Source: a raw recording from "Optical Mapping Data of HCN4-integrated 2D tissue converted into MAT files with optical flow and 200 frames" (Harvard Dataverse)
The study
The authors imaged cultured 2D cardiac tissue described as HCN4-integrated (HCN4 is a pacemaker channel) with a high-speed camera and computed optical flow, not shown here. The project README lists neonatal rat ventricular cardiomyocytes and calcium imaging; both are inferred to apply here.

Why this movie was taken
It is one of 25 recordings, not chosen for its content; most with the same code appear to be repeats of one tissue. Grey level is the authors' normalised signal: brighter means higher intracellular calcium (inferred). It shows change over time, not anatomy or single cells; dark grey can be resting tissue or no tissue. The baseline was removed, apparently by a temporal high-pass filter, so darkening below baseline after a bright phase and slow recovery from it can be filter effects. A 3 x 3 pixel spatial filter is listed. The 300 frames are each the mean of two stored frames (201-800 of 4,000), 164 x 164 pixels enlarged 2x, at one fixed contrast. Frame rate, scale, indicator, location of HCN4 cells, and any pacing or drug are unknown.

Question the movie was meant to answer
The record states none; a reasonable one is how does the calcium signal vary across this tissue and over time?

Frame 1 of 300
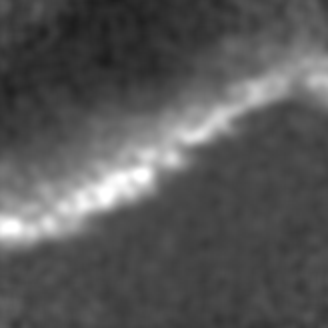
The tissue is a cultured sheet, probably neonatal rat ventricular cardiomyocytes, with cells carrying the pacemaker channel HCN4 at unknown sites. In cardiac sheets generally, an action potential opens L-type calcium channels, the entering calcium triggers ryanodine receptors to release more from the sarcoplasmic reticulum, and SERCA and sodium-calcium exchange then clear it. Gap junctions pass depolarising current to neighbours, so excitation spreads as a wave. HCN4 carries an inward current that can drive spontaneous firing, so the recording can show where waves arise, how they travel and whether they repeat.

A narrow band of cells spanning the sheet is now in its calcium upstroke or near its peak, most likely part of a propagating wavefront. The band ends abruptly against evenly grey, apparently unexcited tissue on one side and fades gradually on the other, as expected if calcium rises fast at the front and falls more slowly behind it. The wave is therefore probably advancing into the even side, which later frames must confirm. Farther behind, the signal dips below that grey, possibly a filter undershoot after an earlier transient. Cells along the band differ in brightness, perhaps through uneven activation, cell density or dye loading. Neither the wave's origin nor any pacing is evident yet.

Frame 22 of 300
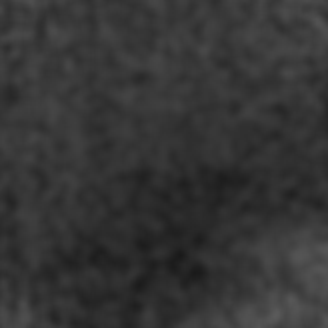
The wave has crossed the formerly quiet tissue and passed through the field, confirming the direction inferred earlier. The sharp edge kept advancing into resting cells while calcium fell behind it, as expected if gap-junction current brings each next cell to threshold and release then outpaces clearance by SERCA and sodium-calcium exchange. At a site midway along the path, cells brightened within a few frames and lost most of their signal over roughly the next seven to ten.

The front was not straight: one stretch ran ahead, leaving a notch of unexcited cells that filled by frame 8, and the last resting pocket was then approached from two sides. Local differences in coupling, excitability or cell alignment could cause this; the frames cannot separate them.

Now only the last-activated corner keeps a faint calcium tail. Tissue just behind it is darkest and earlier-activated tissue has lightened, so recovery follows activation order, though the filter may create the dip. No wave turned back, consistent with refractory cells behind the front.

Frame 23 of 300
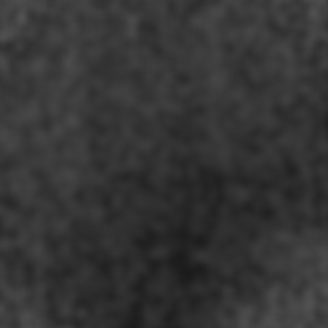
The last-activated cells are still clearing calcium, and no other part of the sheet has started a new transient. The faint tail in their corner dims and shrinks toward the edge of the field in this single frame step, continuing the decline already under way. SERCA pumping calcium back into the sarcoplasmic reticulum and sodium-calcium exchange removing it across the membrane probably account for most of this fall, although the baseline filter may exaggerate it.

The tissue just behind the tail remains the darkest, so the sheet keeps its recovery gradient in activation order. The fine mottling elsewhere rearranges from one frame to the next without spreading, so it is best read as noise, not local calcium release. The sheet is therefore between waves here. A quiet signal cannot show whether the cells have regained excitability, or whether HCN4 current is depolarising any of them toward another beat.

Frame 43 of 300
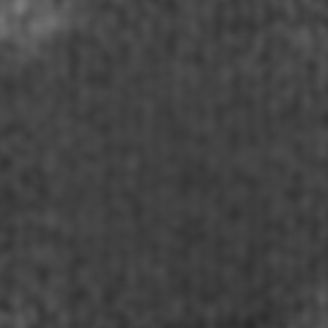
The sheet has finished recovering, and a new calcium transient has begun in the corner diagonally opposite the last-activated one. First, the last tail of calcium faded and the darkest zone shifted into that final corner by frame 30, then lightened until the field was nearly even by frames 36 to 40. Recovery thus ended where activation ended, although the filter may set part of its timing.

The new bright patch was absent at frame 40 and clear by frame 43, larger and more coherent than the noise. These cells are probably firing action potentials and releasing sarcoplasmic calcium, so they at least have regained excitability. The rest of the sheet has not yet responded.

The activity may start here or enter from tissue beyond the field. HCN4-driven firing, external pacing or a re-entrant wave could each explain it. If it spreads toward the opposite corner, it would repeat the previous wave's general direction.

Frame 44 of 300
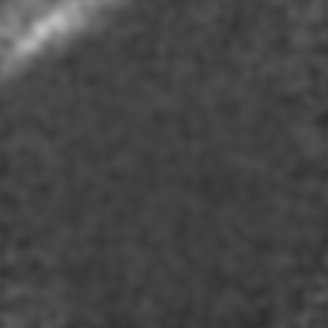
The new transient is now a propagating wave: excitation is recruiting resting cells beyond the corner, and calcium has climbed steeply in a diagonal band facing the opposite corner. In one frame step the faint patch became this much brighter band, and its leading edge moved into tissue that was at baseline. Probably, current through gap junctions brings these cells to threshold and sarcoplasmic release drives the steep rise, while the sheet ahead remains unexcited. The heading so far matches the previous wave, which favours a repeated source or route.

Cells nearer the corner are dimmer than the band but have risen since a frame ago, so their lower signal is not recovery. The previous wave was also weak in the corners it crossed, so this dimness probably comes from the outer limit of a round field of tissue, dye or light, and is not a special property of the cells where the wave enters. The band already reaches both edges beside the corner, so its source may lie at the corner or outside the field. HCN4 firing, pacing and re-entry all remain possible.

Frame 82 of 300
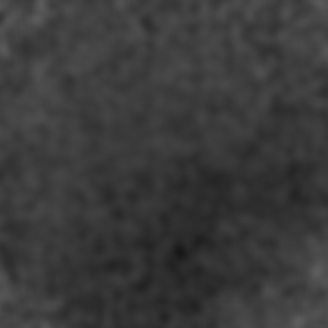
The second wave has crossed the whole field, and the sheet is finishing its recovery. The front's pace was not uniform. It left the starting corner fast, slowed to about half that speed by frames 49 to 53, held fairly steady across the middle and quickened toward the last corner. Each strip of cells probably excites the next through gap junctions, so these changes could reflect local coupling, fibre alignment or, near the end, merging of fronts. Cells went from baseline to bright and back down within roughly a dozen frames, and none behind the front re-excited. By frame 76 only a broad, fading calcium tail remained in the final corner, and it is now almost gone, with the darkest tissue just behind it.

This wave closely resembles the first. It had the same heading, and at frame 63 a notch of resting cells lay between the main front and a limb running along one side. The notch had closed by frame 69, and a last resting pocket at the side of the final corner was then closed in from two directions by about frame 73, as before. Such repetition favours lasting features of the tissue, such as uneven coupling or fibre alignment, over chance, though the side limb could also enter from beyond the field.

The tail stage recurs after roughly 59 frames. A regular source, whether HCN4-driven, paced or re-entrant, would start the next wave near frame 100.

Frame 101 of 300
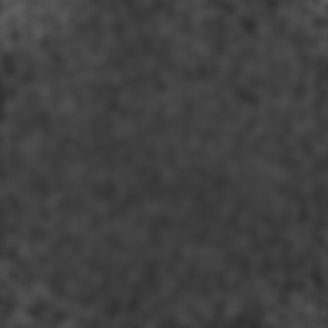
The sheet has finished recovering from the second wave and is back at an even baseline, with perhaps the first hint of a third transient in the corner where the second wave first appeared. The last-activated cells cleared their remaining calcium, leaving only a trace at the extreme corner by frame 91. The darkest zone followed into that corner and had nearly evened out by frames 95 to 98. These stages trail the first wave's by about 60 frames, so recovery is as repeatable as conduction, although the filter would also reproduce its own dip after each similar transient.

At frame 101 the cells of the starting corner are slightly brighter than the rest of the sheet. This barely exceeds the noise, but its place and timing fit the predicted beat, so a few cells may be starting to release calcium. No other region fired during the pause, so the frames show no competing pacemaker site in view. HCN4 firing, pacing and re-entry remain unseparated.

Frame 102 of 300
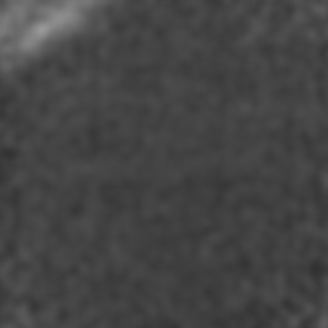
The third transient is now under way: cells in the starting corner have begun a steep calcium upstroke, confirming that the slight brightening one frame ago was probably its foot. In a single step they rose well above the noise into a diagonal band reaching both edges beside the corner, as the second wave did at frames 43 to 44. The interval is therefore about 58 to 59 frames, close to the beat predicted for near frame 100.

Sarcoplasmic release probably drives this rise, while cells beyond the band remain at baseline and have yet to be recruited. Cells nearer the corner are again dimmer than the band. Because the corners crossed later in each wave are dim too, this probably marks the outer limit of a round field of tissue, dye or light, not the activation order or the nature of the cells there.

A regular driver at or beyond this corner fits best, but HCN4-driven firing, pacing and stable re-entry outside the field could all keep such time.

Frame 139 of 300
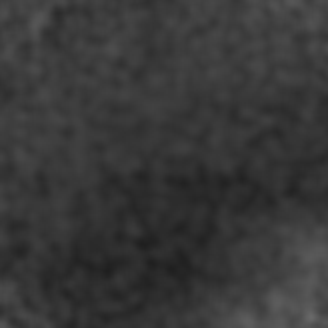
The third excitation has swept the whole sheet, and only its last-activated corner still holds a faint calcium tail. The front repeated the second wave's pace, fast near the starting corner, about half that speed by frames 107 to 111, fairly steady in the middle and quicker at the end. It moved into cells at baseline, so each strip probably supplied enough gap-junction current to fire the next. Midway along the path, cells bright at frame 108 had fallen to or below baseline by frames 114 to 121 and did not re-fire.

By frame 121 the wave had again split into a main front and a limb along one side, enclosing a notch of unexcited cells. These cells had fired by frame 127, part of them staying bright behind the merged front. The bright cells fired about two frames after the rest of the notch, and their transients lasted no longer than elsewhere in the sheet, so they are late, not slow to clear calcium. A third notch in a similar place strengthens the case for lasting local slowing of conduction.

The tail has faded slightly less than at frame 82, matching frames 80 to 81 best, so the stages are 58 to 59 frames apart and the rhythm holds; the next upstroke is expected near frame 160. Its driver remains unidentified.

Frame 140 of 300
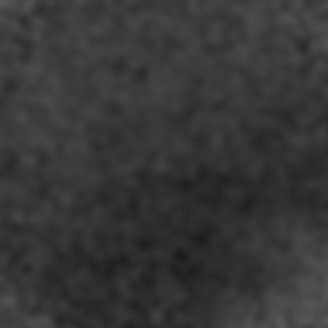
The last-activated cells are still clearing calcium from the third wave, and no new transient has begun. Their faint tail dims slightly and draws closer to its corner in this one step, while the tissue just behind it stays darkest. This slow, graded fall contrasts with the upstroke at frames 101 to 102, when cells rose well above the noise in a single step. Such asymmetry is expected if release through ryanodine receptors is abrupt and self-reinforcing, whereas removal by SERCA and sodium-calcium exchange is gradual, though the filter also shapes the late decline.

Small patches elsewhere, including one at the extreme edge of the starting corner, are slightly brighter, but no more than the usual frame-to-frame flicker. They are not evidence of an early beat. The sheet is where the rhythm predicts, in late recovery about 20 frames before the next expected upstroke, and this step says nothing new about the driver.

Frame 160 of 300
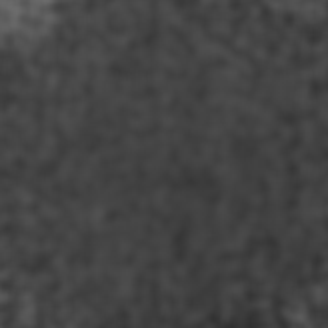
The sheet has finished recovering from the third wave, and cells in the starting corner have begun a fourth calcium transient on schedule. The last-activated cells lost nearly all their remaining calcium by about frame 150, the darkest zone followed into that corner, and the field was almost even by frames 153 to 157. The starting patch was absent at frame 157 and stands clearly above the flicker at 160, while the tissue beyond is still at baseline. It matches the second transient's early stage at frame 43, so successive starts remain about 58 to 59 frames apart.

Cells midway along the path stay bright for only about a dozen frames of each cycle, so they probably have ample time to restore excitability and sarcoplasmic calcium, which would explain why every beat so far has crossed the sheet. The quiet pause also argues against a re-entrant circuit lying wholly within view. HCN4 firing, pacing and re-entry through tissue outside the field remain possible.

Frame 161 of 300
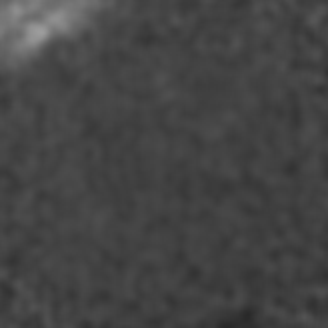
The fourth transient has become a propagating wave: cells around the starting corner are in a steep calcium upstroke, and the front has recruited tissue that was at baseline one frame ago. The faint patch has brightened into a diagonal band reaching both adjoining edges, strongest near its leading side, while the sheet ahead stays quiet. Ryanodine-receptor release probably drives this rise, with gap-junction current bringing the next cells to threshold. Comparable stages at frames 44, 102 and 161 are 58 to 59 frames apart, so the driver remains regular.

The excited front cuts across the corner almost straight, without bulging outward as expected for a point source in the corner of a uniform sheet. This weakly favours a wave entering from beyond the field, although directional conduction or an extended source could also flatten it. Cells nearest the corner are again somewhat dimmer than the band's brightest part, but have risen since the last frame, so that dimness is not recovery.

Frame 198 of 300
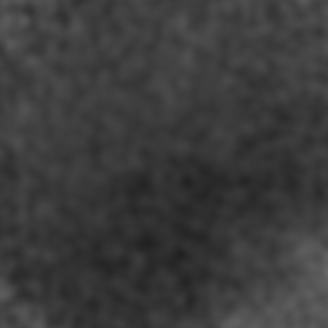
The fourth excitation has crossed the whole sheet, and only the last-activated corner still holds a broad, fading calcium tail. The front slowed after leaving the starting corner, kept a fairly even pace through the middle and quickened at the end, as in earlier waves. Some cells bright at frame 167 were back near baseline by 173, and none re-fired, so release probably again outran clearance only briefly.

The wave's shape shows how the recurring notch forms. The front was nearly straight at frame 167, began to bend near one side at 173, and by 179 that side led as a limb, joined to the main front by a weaker stretch. The limb travelled no faster than the undisturbed main front; the stretch between them fell behind. Local conduction delay therefore explains the notch better than a fast path along the side, though excitation arriving from beyond the field could still help the limb. The notch had fired by 186, leaving a bright streak behind the front, cells activated about two frames late where the two limbs met.

The tail stage returns 59 frames after frame 139, so the next upstroke is expected near frame 219. The driver remains unidentified.

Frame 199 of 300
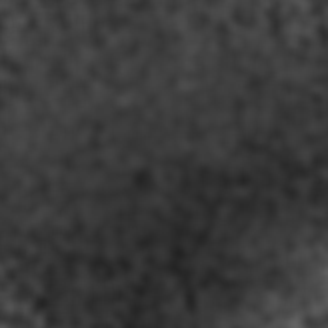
The last-activated cells are still clearing calcium from the fourth wave, and no new transient has started. In this single step their tail dims and draws back toward its corner, and cells along its inner margin fall close to the level of the dark, earlier-recovering tissue beside them. The tail therefore shrinks from the side the wave came from, as expected if each strip of cells began uptake by SERCA and extrusion by sodium-calcium exchange in the order it fired; the filter may deepen the fall.

A small patch at the neighbouring corner, on the late-recovering side of the sheet, is slightly bright in both frames. It could be leftover calcium in late-activated cells, but it barely exceeds the flicker, which is strong near the edges, and it does not spread. The starting corner shows no upstroke, consistent with a next beat about 20 frames away. This step adds nothing about the driver.

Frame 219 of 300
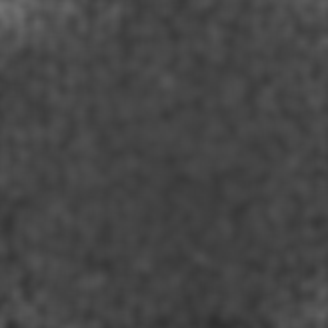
The sheet has finished recovering from the fourth wave, and cells in the starting corner are beginning a fifth calcium transient on time. The last-activated cells kept only a trace of calcium at their extreme corner by frames 202 to 206. The darkest zone then moved into that corner by 209, and the field was nearly even by 212 to 216.

The new patch was absent at frame 216 and now exceeds the brightness at the other corners, though it is still faint and has not spread. Similar early stages at frames 43, 160 and 219 average just under 59 frames per beat, with no visible drift. Such steadiness suits pacing, but a stable HCN4-driven focus or re-entrant circuit outside the field could match it over so few beats.

The neighbouring-corner patch noted at frame 199 faded, then reappeared at 212 as other corners also brightened, so it was probably edge flicker, not leftover calcium.

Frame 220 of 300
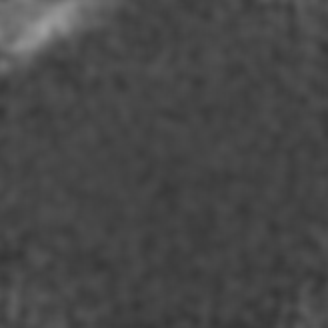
The fifth transient has become a propagating wave, confirming that last frame's faint patch was its foot. Cells in the starting corner have entered a steep calcium upstroke, forming a diagonal band that reaches both adjoining edges, while the sheet ahead is still at baseline. Ryanodine-receptor release probably drives the rise, with gap-junction current recruiting the next cells.

Comparable stages now fall at frames 44, 102, 161 and 220, so the intervals of 58, 59 and 59 frames fit a constant period within the one-frame reading error. This steadiness still cannot separate pacing from a stable HCN4-driven focus or re-entry outside the field.

The band again cuts almost straight across the corner, and cells nearest the corner are dimmer than its brightest stretch although they too have risen since frame 219. All four corners give similarly weak transients in every wave, so this dimness marks the limit of a round field of tissue, dye or light. It indicates neither early recovery nor unusual cells at the wave's entry.

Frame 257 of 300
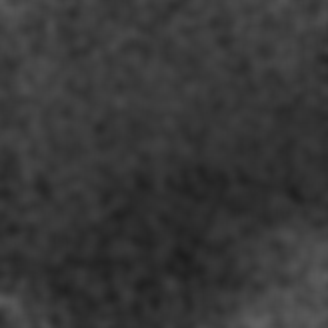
The fifth excitation has crossed the whole sheet, and only the last-activated corner still holds a faint calcium tail. From frame 220 to 245 the front advanced into resting cells with the same changes of pace as before, fast out of the starting corner and slower but fairly even across the middle. Cells bright at frame 226 had fallen to or below baseline by 239 and did not re-fire.

The notch returned in the same place: the front was nearly straight at 232, and by 239 one side led as a limb, joined to the main front by a thin, weaker stretch. The enclosed cells had fired by 245, leaving a bright streak behind the front. Such cells probably receive gap-junction current from two sides, which would help the gap close quickly even if their own coupling or excitability is low; merging fronts speed up locally in patterned monolayers of engineered excitable cells (PMC6062105). All five waves have shown this notch, so it looks like a fixed property of the tissue, not a beat-to-beat alternation.

The tail stage recurs 59 frames after frame 198, so the next upstroke is expected near frame 278. The driver remains unidentified.

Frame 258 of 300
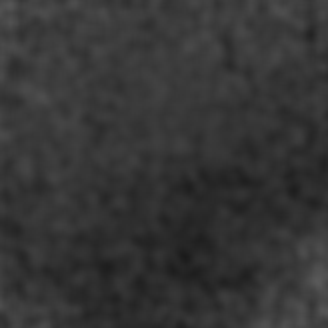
The last-activated cells are still clearing calcium from the fifth wave, and no new transient has begun. Their tail dims slightly and its inner part sinks toward the level of the darker tissue beside it, leaving the clearest signal near the edges of the final corner. SERCA uptake and sodium-calcium exchange probably drive this fall, with the filter perhaps deepening it.

The same stage appeared 59 frames ago with a similar retreat, so clearance shows no obvious slowing from beat to beat. That suggests the cells are keeping pace with the rhythm, but removal of the baseline would hide any slow build-up of resting calcium.

A small bright patch at the neighbouring corner in frame 257 has largely gone, which fits edge flicker, as concluded at frame 219. The starting corner shows no upstroke, consistent with a next beat about 20 frames away. This step adds nothing about the driver.

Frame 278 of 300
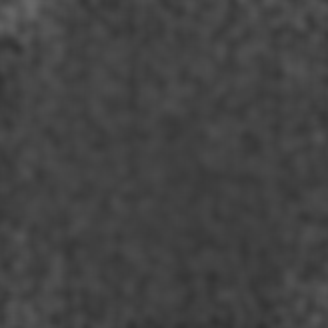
The sheet has finished recovering from the fifth wave, and cells in the starting corner are beginning a sixth calcium transient at the predicted time. In the last-activated corner, cells kept only a trace of calcium from frame 261 to 268 while the darkest zone narrowed toward them. The field was nearly even by 271 to 275, so recovery again ended where activation ended, with the filter still able to shape this stage.

The starting patch was not distinct at frame 275 but now stands above the flicker, brightest at the field's margin, while tissue beyond remains at baseline. Release through ryanodine receptors has probably begun there but has not yet recruited the sheet. Similar early stages at frames 160, 219 and 278 are 59 frames apart.

No slow calcium rise is evident before this upstroke, but that does not exclude an HCN4-driven focus, because pacemaker depolarisation need not raise calcium visibly. Pacing and re-entry outside the field also remain possible.

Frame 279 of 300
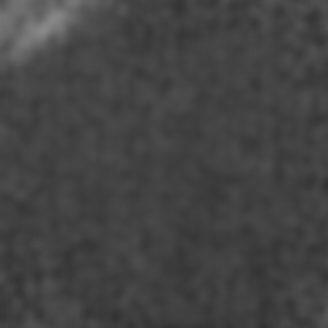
The sixth excitation is now recruiting the sheet, confirming that the faint patch one frame ago was the foot of a real upstroke. Cells in the starting corner have jumped well above the noise in a single step, forming a diagonal band that reaches both adjoining edges, and its leading side now lies in tissue that was at baseline. Ryanodine-receptor release probably drives this rise, while gap-junction current brings the next cells to threshold; the sheet ahead has not yet responded.

Comparable stages fall at frames 44, 102, 161, 220 and 279, so the last three intervals are all 59 frames. The cells have evidently regained excitability before each beat, with no skipped or early activation at this corner. That regularity still fits pacing, a stable HCN4-driven focus or re-entry outside the field. If conduction is unchanged, the side limb and notch should reappear near frame 298.

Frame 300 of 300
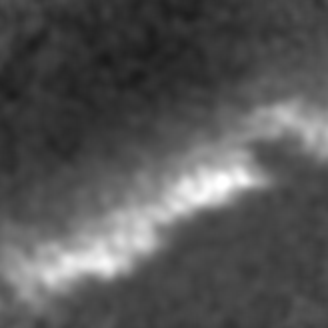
The sixth excitation is midway across the sheet, and the side limb and notch have reappeared about when predicted. From frame 279 to 293 the front advanced nearly straight into resting cells, bending only where it met one side. Then part of the front beside that limb stalled in place from about frame 294 to 297 while the stretches on both sides moved on. By 300 it had resumed at roughly half the main front's pace, leaving a notch of cells still at baseline. This stall points to locally slow conduction, probably from poor coupling, low excitability or unfavourable fibre alignment. The limb itself travels no faster than the main front does elsewhere, so a fast path along the side is not needed, although excitation arriving from outside could add to it.

Behind the front, cells bright at 286 had dropped below baseline by 297 without re-firing, though the filter probably deepens that dip.

The recording ends before the notch closes. Across six waves, timing and route stayed stable, yet pacing, an HCN4-driven focus and re-entry outside the field remain unseparated.

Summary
The tissue is a coupled cardiac sheet that conducted six calcium waves. In each wave, cells probably fired action potentials, released sarcoplasmic calcium through ryanodine receptors and excited their neighbours through gap junctions. SERCA and sodium-calcium exchange then cleared the calcium, though the baseline filter may shape late recovery. The first wave was already crossing at frame 1. Five more appeared in the same corner, with clear upstrokes at frames 44, 102, 161, 220 and 279, every 58 to 59 frames. Each front crossed resting cells toward the opposite corner, leaving the starting corner fast, slowing to about half that speed, then quickening near the end. Cells midway along the path stayed bright for roughly a dozen frames or less. A stretch of the front beside one edge repeatedly fell behind a limb along that side, leaving a notch of unexcited cells. Five waves finished, closing a last pocket from two sides and leaving fading tails in the last corner at frames 22, 82, 139, 198 and 257, followed by near-even rest. The sixth was midway at frame 300, its notch still open. No wave turned back, failed or met a separate wave travelling against it.

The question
The movie answers the question partly. The pattern is clear: calcium rises as a travelling band, falls in activation order and repeats with a steady period and route. Frames 1 and 300 show the sharp front and graded wake, frame 82 shows late recovery, and frames 160 and 220 show the start of a beat in the same corner. Frames 239 and 300 show the notch. Speed and rate in physical units are unavailable, and the filtered, normalised signal cannot give resting calcium or true decay times. The driver is also unresolved: pacing, an HCN4-driven focus and re-entry outside the field all fit. A steady period alone does not exclude re-entry, which can be highly stable in neonatal rat monolayers (PMC4452796). Three other recordings with the same code show waves from this corner at other intervals: near 36 frames, drifting from 37 to 38, and 60 shortening once to 50. If these are the same tissue, the route is kept while the rate changes, which weakly disfavours a single circuit or stimulator of fixed period.

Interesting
First, the notch recurs in all six waves. It is a lasting feature (high confidence). The front stalls for about three frames along a short line while the side limb moves no faster than the main front, so local slow conduction is the likelier cause (moderate to high). Excitation from beyond that side may contribute: in recording 1230, early waves entered separately from there. Pacing from several sides, then staining connexin 43 and cell alignment at that site, would show whether the delay depends on direction and structure.

Second, the front enters almost straight, so the wave may arise outside the field (low confidence). The dim cells nearest the corner say nothing about the source, because all four corners are equally weak, as at the limit of a round field of tissue, dye or light. A wider field, voltage imaging and HCN4 staining would locate the source. Pacing records and an HCN blocker such as ivabradine would test the driver.

Third, a bright streak persisted behind the merged front at frames 127, 186 and 245. Its cells fired about two frames after the rest of the notch, and their transients were no longer than elsewhere, so late activation explains it (moderate to high) and slow clearance is not needed. Voltage recorded together with unfiltered calcium would show whether the delay is in the action potential itself.

